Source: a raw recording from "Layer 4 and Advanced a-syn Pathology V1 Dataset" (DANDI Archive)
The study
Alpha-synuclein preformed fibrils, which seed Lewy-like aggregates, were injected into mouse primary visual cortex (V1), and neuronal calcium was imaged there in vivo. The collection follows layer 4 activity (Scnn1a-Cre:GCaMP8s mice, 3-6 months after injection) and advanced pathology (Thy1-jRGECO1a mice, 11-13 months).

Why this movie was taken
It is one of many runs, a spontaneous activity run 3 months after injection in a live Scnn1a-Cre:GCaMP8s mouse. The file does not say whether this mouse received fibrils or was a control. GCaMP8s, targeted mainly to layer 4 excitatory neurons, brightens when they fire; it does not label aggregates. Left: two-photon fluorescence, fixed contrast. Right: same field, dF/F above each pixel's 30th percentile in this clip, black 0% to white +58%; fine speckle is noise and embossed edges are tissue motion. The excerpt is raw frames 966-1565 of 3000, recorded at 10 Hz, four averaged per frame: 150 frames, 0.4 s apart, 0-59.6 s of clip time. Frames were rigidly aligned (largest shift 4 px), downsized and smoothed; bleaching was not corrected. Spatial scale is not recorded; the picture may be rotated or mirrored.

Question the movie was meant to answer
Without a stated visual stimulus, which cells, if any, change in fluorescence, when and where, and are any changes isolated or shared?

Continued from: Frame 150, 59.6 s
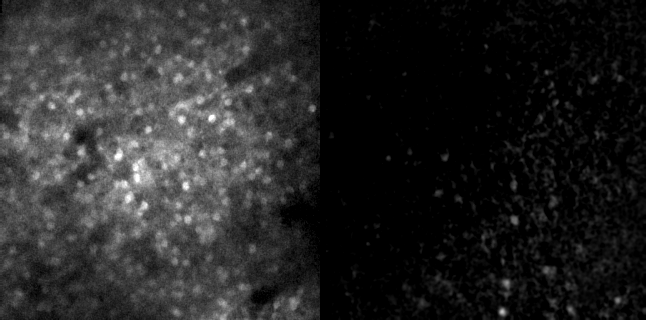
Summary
Layer 4 excitatory neurons receive thalamic input and excite one another locally. Spiking admits calcium, which brightens GCaMP8s in their somata and in the surrounding dendrites and axons. Over this minute the network alternated between near quiet and weak, broad rises, often in pulses of a second or less, while changing sets of cells fired in bursts or long bouts. An early series of pulses grew from about 2.4 s, recruited most cells near 7.2 s (about thirty standing out) and ended by 10.0 s. Others came at 11.6-14.4, 26.8-28.8 and 32.0-34.8 s, and a long run of pulses lasted from 37.6 to 48.8 s, again with many cells. The deepest quiet was at 16-18 s. Common input or brain-state changes probably drove much of this. Resting somata stayed about as sharp during most rises as between them, but blur at 28.4 s and 32.4-33.6 s distorted parts of two events. One lower-central soma was active for most of the first 16 s, again from 21.6 to 28.8 s, and a third time from 39.6 to about 45 s. By 59.6 s the network was nearly silent; the field's lowest level did not fall progressively, so bleaching is not needed to explain that.

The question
The movie answers this partly. Isolated activity is clear: individual somata stay bright while the neuropil is near baseline, including the lower-central soma at 0.0 s, an upper-edge soma at 35.6 s, the central soma at 51.6 s and a bottom-edge soma at 57.6 s. Shared activity is likely: many cells are up together at 7.2 and 43.6 s, and the neuropil rises field-wide at 12.0, 27.6, 38.0 and 44.0 s without loss of sharpness. Stimulus-independent neuropil changes coherent across the cortical surface are known in layer 2/3 of mouse V1 (PMC5519560). The lifts at 32.8-33.6 and 36.4 s are less certain because the tissue moved. The movie cannot show what drives these changes, or whether alpha-synuclein affects them.

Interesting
1. A few neurons have multi-second bouts that outlast the neuropil's swings; the lower-central soma fires through lulls and keeps nearly the same signal as the field lifts at 26.8-27.6 s. This could reflect intrinsic excitability or private input. I am fairly sure of the bouts, unsure of the cause. The full recording, with cell-attached recordings, would test it, and fibril-injected and control mice could be compared.

2. The rises are usually strongest in the upper-left tissue, but the other regions rise with no delay visible at 0.4 s. This suggests input shared across the field with a local bias, though expression or tilt could contribute. My confidence is moderate for the absence of a slow wave and low for the bias. The original 10 Hz frames, an inert reference fluorophore, and pupil and locomotion tracking would separate these.

3. Nearby cells sometimes overlap in their bouts and then split, as in the trio at 28.0-28.8 s and the left-edge group at 46.4-49.2 s. They may share local input; confidence is low, since each was seen once and the trio's members started at different times. Repeated correlations tested against shuffled timing, then single-cell photostimulation, could reveal real coupling.

